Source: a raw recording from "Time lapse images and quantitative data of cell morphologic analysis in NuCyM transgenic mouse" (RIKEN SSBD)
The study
The archive presents NuCyM, a genetically encoded marker for analysing cell morphology. mCherry labels nuclei (histone H1) and plasma membranes (KRas CAAX); iRFP labels cytoplasm but was not imaged here. The set holds this one liver time-lapse and recordings of two cysts of NuCyM-expressing MDCK cells in 3D gel.

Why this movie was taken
No specific reason is given; it is the set's only liver recording, in a collection made for cell morphology analysis. No treatment is recorded. Intravital imaging in an anaesthetised mouse is inferred, not stated; the archive's title (cleared liver, light-sheet) does not match the file, and the animal's state is unknown. Grey is mCherry, two-photon excited at 1040 nm, with nuclei and membranes in one channel and autofluorescence not separated. Single panel, 7 frames, 30 min apart, 0 to 180 min; 0.497 µm per pixel, field 254 µm wide. Each frame is the mean of a 3 µm slab from a 32-plane stack (1 µm steps), moved in z to follow one layer through about 21 µm of focus drift. Sideways drift and bleaching are not corrected; contrast is fixed, gamma 0.7. The last 7 time points (210-390 min) are omitted because the tissue is no longer visible.

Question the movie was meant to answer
None is stated; a neutral one is, what, if anything, changes in the nuclei, cell outlines and other signal over 3 h, and can it be told apart from drift or focus change?

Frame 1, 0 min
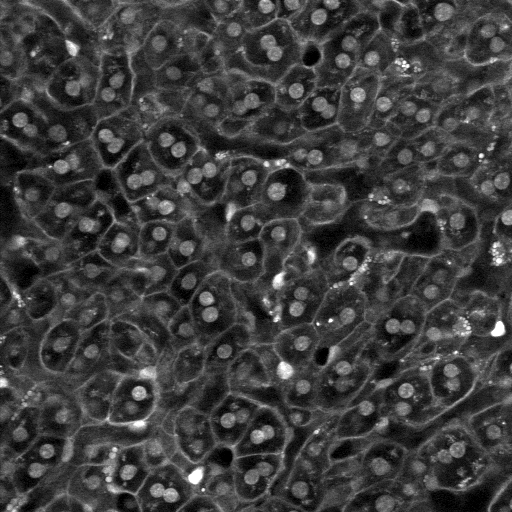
This is liver parenchyma, built from plates of polygonal hepatocytes with blood sinusoids running between them. Hepatocytes normally exchange metabolites and proteins with blood across their sinusoidal faces and secrete bile into fine canaliculi between neighbours. Endothelial, Kupffer and stellate cells line or flank the sinusoids.

Histone H1-mCherry marks chromatin and KRas CAAX-mCherry marks plasma membrane, so the series can test whether nuclei and cell borders hold their form over 3 h. It reports neither blood flow nor bile secretion.

At the start the epithelium looks intact. Hepatocytes roughly 20-30 µm across meet along continuous borders, and their round, smooth nuclei, about 7-8 µm wide, show no clear mitotic figures or widespread condensation. Many cells hold two nuclei, as is common in adult rodent liver, where hepatocytes often complete mitosis without cytokinesis; a single nucleus may simply have its partner outside this slab. The dark, unlabelled channels and round gaps between plates are probably sinusoids cut lengthwise and across. The small, intense, irregular bodies beside them are probably nuclei or bodies of non-parenchymal cells. Other cells squeezed between hepatocytes carry clusters of smooth round beads, many 1.5-3 µm wide, in one case flanking a dim angular body. These are probably stellate cells with lipid droplets, although large lysosomes or lipofuscin in hepatocytes or Kupffer cells remain possible. Fainter mottled granules inside some hepatocytes are a separate population and may be Golgi, endosomes or lysosomes; one shared channel cannot tell reporter from autofluorescence.

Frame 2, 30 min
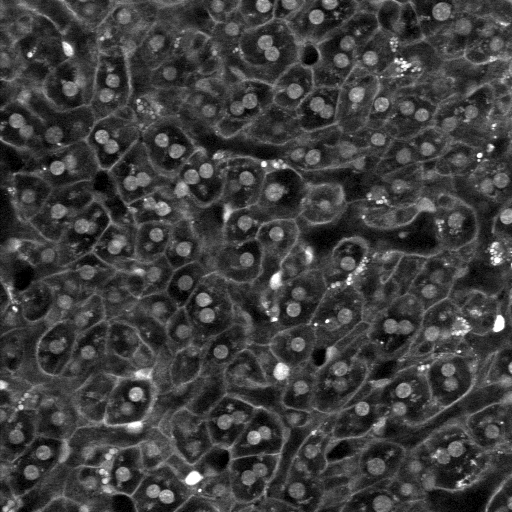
The parenchyma holds its architecture over this half hour. The same hepatocytes keep the same neighbours, paired nuclei keep almost the same spacing, and no nucleus enters mitosis or condenses, as expected of adult liver, where hepatocytes are mostly quiescent and bound by stable junctions.

The tissue does shift by about 0.5 to 2 µm, more on one side than the other, so the plates probably stretched, swelled or tilted slightly. Tilt and focus could also explain small local changes: a hepatocyte beside the large sinusoid, whose nucleus was only a dim blur, now shows it more sharply. No nucleus that could be traced drops out, so the depth cannot have moved far.

The sinusoid lumens remain open, though this does not show whether blood is flowing. Most intense bodies beside them stay put, fitting resident non-parenchymal cells. One fragmented cluster changes outline slightly; a Kupffer cell extending processes could do this, but so could a shifted section. Most beaded clusters brighten by about a tenth while the hepatocyte nuclei do not, a small change that one interval cannot separate from refocusing.

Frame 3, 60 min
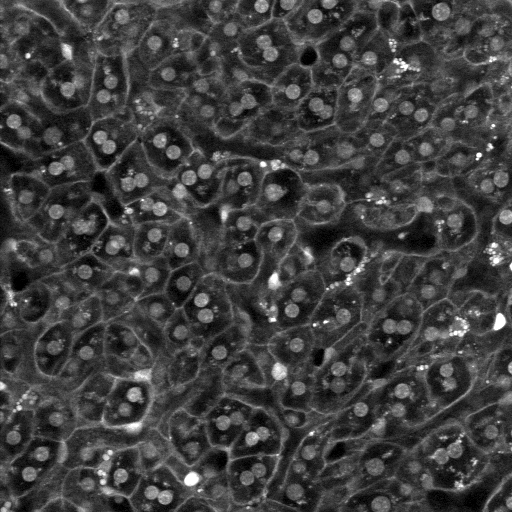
One hepatocyte beside the branching sinusoid now shows a ragged mass where its nuclei were, while its neighbours stay quiescent. At 30 min it held a smooth round nucleus with a dimmer one partly behind it, and a small granular body close by. Now mCherry marks a mottled, lobed mass about 12 µm long. That is close to the span of the two overlapping nuclei, about 10 µm, plus the granular body, so the likeliest reading is a binucleate interphase cell with membrane-bearing or lysosomal granules gathering against its nuclei. Entry into mitosis is an alternative, since both nuclei of a binucleate hepatocyte can condense together, but the mass is no brighter than interphase nuclei nearby, as condensed H1-labelled chromatin should be. No plate or separating chromosomes are visible, and the cell's border is continuous, with no clear rounding or blebbing.

Other hepatocytes point the same way. Small mottled tufts become slightly more conspicuous close to nuclei that stay round and crisp, so a general focus shift does not explain them easily. The beaded clusters between cells brighten slightly too.

The plates keep their cell neighbours and open lumens despite a sideways shift of up to about 1 µm, largest on this side.

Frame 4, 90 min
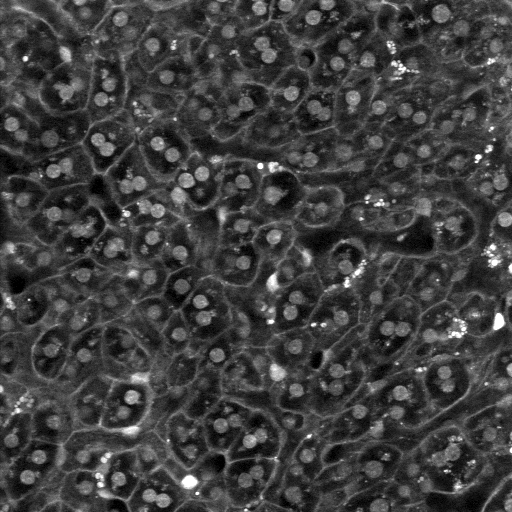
The suspected mitosis looks less likely. The hepatocyte beside the branching sinusoid still holds a ragged mass, now about 13 µm long and more drawn out, but its chromatin has neither aligned into a plate nor separated. The mass is no brighter than the interphase nuclei around it, whereas condensed H1-labelled chromosomes should stand out. Small granules lie around it, and the cell has not rounded up. A hepatocyte a few cells away now shows a similar irregular mass pressed against a smooth nucleus, and other cells carry slightly larger granule tufts beside nuclei that remain round and unchanged in width. The simplest reading is perinuclear vesicles, Golgi-endosomal membrane or lysosomes gathering against intact nuclei, since a change of depth large enough to bring them in should also have changed the nuclear profiles. A stalled division or a damaged nucleus remains possible in the first cell.

The plates otherwise keep their neighbours and paired nuclei, shifting by about 1-2 µm. One small round lumen now contains a faint body, about 6 µm across, possibly a passing or wall-attached cell, or simply its wall at another depth.

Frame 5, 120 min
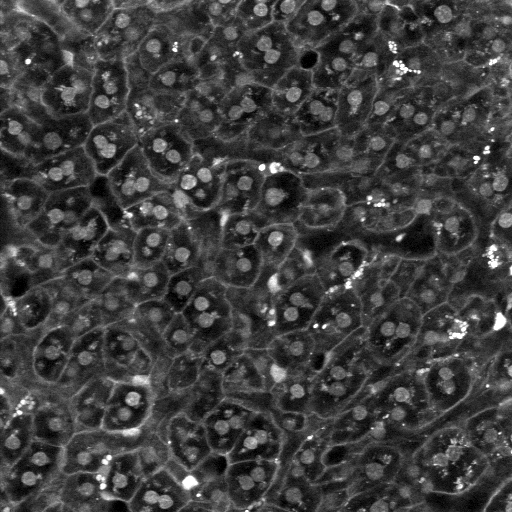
The hepatocytes remain in interphase, and this interval further weakens the idea of a division. The ragged mass beside the branching sinusoid keeps almost the same drawn-out shape and modest brightness. Sixty minutes after it appeared it has formed no plate and split into no daughter sets, and its cell has not rounded.

Mottled tufts lie against nuclei in more hepatocytes and grow in cells that already had them, including a large binucleate cell far from this one, blurring some nuclear outlines. They are dimmer than the beaded granules, so they may be Golgi or endosomal membrane carrying KRas CAAX-mCherry, or lysosomes. Their spread probably reflects vesicles gathering near nuclei, perhaps under stress: most nuclei that could be followed keep the same width, and the nuclei by the large sinusoid are still present, though one is dimmer and mottled. The beaded clusters brighten again by about a tenth, without a matching rise in the nuclei, so this signal is also changing on its own.

The small round lumen is empty again, so its faint body passed through or left the plane. An elongated body in the large sinusoid, about 4 µm long, has held its place since the start, suggesting an attached cell or cell process. Cell neighbours persist, with drift of about 1 µm, greatest on the side of the ragged mass.

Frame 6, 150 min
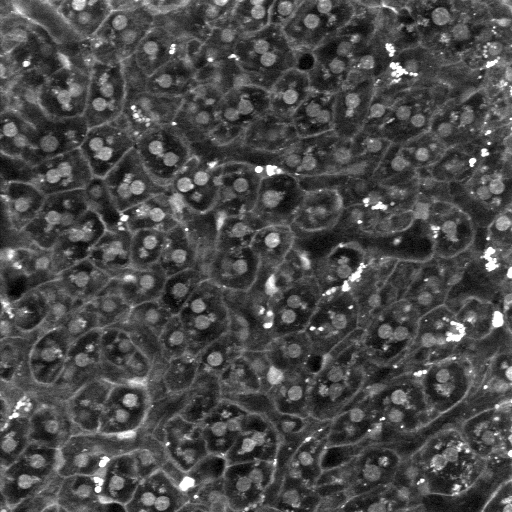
Nearly everything in the tissue brightens over this half hour, but the beaded clusters brighten most. Nuclei and cell borders rise together by roughly a tenth and even the empty lumens lift, which points to a change in excitation, detection or overlying tissue rather than new reporter. Almost all beaded clusters rise further, by at least a fifth and often to saturation, so part of their gain is probably their own.

The ragged mass beside the branching sinusoid now looks like rounded nuclear profile with a cluster of granules against one side. That favours an interphase hepatocyte with a perinuclear vesicle compartment over a stalled division or nuclear breakdown.

The same kind of compartment sits in many hepatocytes. Mottled tufts keep their places beside the same nuclei as at 120 min, and several look lumpier and better defined. Structures that stay put like this are probably Golgi-endosomal membrane or lysosomes. They enlarge even relative to the nuclei, whose widths do not change, so gathering vesicles explain them better than a new depth.

A faint round body about 6 µm across now occupies part of the branching lumen. It may be a blood cell, a lining-cell nucleus or the wall at another level. The elongated body in the large sinusoid is dimmer and rounder than at 120 min but in the same place, as it has been from the start, so it is probably attached. Cell neighbours and paired nuclei persist as the tissue drifts about 1.5-2 µm, fairly evenly.

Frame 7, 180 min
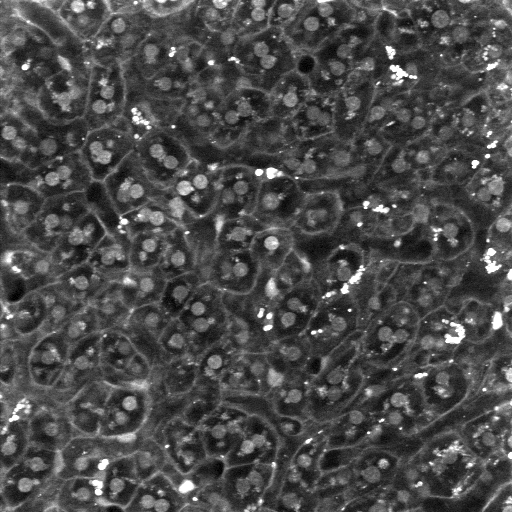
The hepatocytes end the three hours as a quiescent epithelium, and the mitosis suspected at 60 min now has little support. The cell beside the branching sinusoid still shows a rounded nucleus with a granular cluster against it, and it has neither divided nor rounded up. Mottled tufts enlarge again beside many nuclei. In a hepatocyte at the upper left and in the large binucleate cell at the lower right they now cover parts of the nuclear outlines, while elsewhere they sit beside nuclei that stay round and the same width. A neighbour of the branching sinusoid shows its second nucleus more cleanly, so depth has shifted slightly in places, but the shared direction of the tuft change fits real gathering of Golgi-endosomal or lysosomal vesicles near nuclei.

Nuclei and cell borders both dim by roughly a tenth from 150 min, undoing much of the earlier rise. Border signal therefore shows no selective loss that would prove KRas CAAX-mCherry was leaving the plasma membrane for these vesicles. The beaded clusters stay very bright, many of them saturated.

The faint body in the branching sinusoid is gone and its lumen is dark, so it moved on or left the slab. The small body in the large sinusoid is still in place. Other lumens stay open.

Neighbours and nuclear pairs persist despite another 1-1.5 µm of drift. Across the series, no division, cell death or rearrangement stands out from movement and focus change.

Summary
Hepatocytes form plates between blood sinusoids, and adult hepatocytes mostly rest in interphase. H1-mCherry and KRas CAAX-mCherry show that most traceable nuclei, neighbours and binucleate pairs persist from 0 to 180 min, despite stepwise drift of roughly 0.5-2 µm that adds up to about 3-9 µm. Sinusoids also stay open, with transient faint bodies in two lumens at 90 and 150 min and one small body that holds its place in the large sinusoid throughout; flow and bile secretion are not reported.

One ragged nuclear mass at 60 min raised the possibility of mitosis. It never formed a plate or separated, and it is best read as two interphase nuclei with granules gathering against them.

The clearest trends are in the other signal. Beaded clusters between cells brighten from the first interval and are often saturated by 150-180 min, at the same sites. Perinuclear tufts grow in small steps through the whole series, beside nuclei that keep their width of about 7 µm. Steady width argues against depth as the main cause of the tufts, so real gathering of vesicles is more likely. At 150 min nuclei, borders and lumens all brighten together; that step is probably optical.

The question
The movie answers this partly. Nuclei and cell architecture are largely stable: 0, 90 and 180 min show the same neighbourhoods and no convincing division, death or rearrangement. Some nuclei blur or dim through depth or overlying tufts. Borders soften by 180 min, but their signal falls by about the same fraction as the nuclei, so bleaching or focus explains it without membrane loss.

Granular signal does change, as 0, 60, 120 and 180 min show. Clusters rise by a median of at least 1.7-fold, a lower limit because many saturate, while nuclei fall by about a tenth, so a uniform gain in signal cannot explain it. The area of granules within about 5 µm of nuclei grows roughly threefold. The single mCherry channel cannot tell reporter from autofluorescence, and no control separates normal physiology from imaging or anaesthetic stress.

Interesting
1. Beaded clusters brighten across the field, for example beside the large sinusoid. Smooth beads, many 1.5-3 µm wide, flanking a dim angular body between hepatocytes suggest stellate-cell lipid droplets, with lysosomes or lipofuscin as alternatives. Vitamin A autofluorescence in such cells is excited by ultraviolet, emits blue and fades within seconds (PMC9102395), so steady brightening points to something else, perhaps a fluorescent product made by the laser. The brightening is quite certain; identity and cause are not. Spectral or lifetime imaging, a stellate-cell marker, unlabelled littermates and a lower laser dose would test this.

2. Perinuclear tufts grow from the first hour to 180 min in most hepatocytes followed. Hepatocytes may be moving KRas CAAX-mCherry membrane into Golgi, endosomes or lysosomes: in cultured MDCK cells, glucose starvation displaces the KRas anchor from the plasma membrane (PMC9884228), and mCherry stays fluorescent in lysosomes (PMC3931630). The border signal shows no selective loss here, so the source is open. Growth is fairly certain, its mechanism a guess. Full-stack registration, organelle markers and membrane-to-interior measurements would help.

3. Nuclear size differs between hepatocytes: some single nuclei are about 8.5-9 µm wide, against about 7 µm for typical ones, and a large one by the main sinusoid stays large. That is about twice the volume if the nuclei are spheres, as expected if it reflects ploidy, since larger hepatocyte nuclei often carry more DNA. The size difference is fairly sure, ploidy only probable. Three-dimensional nuclear volumes with quantitative DNA staining would test it.

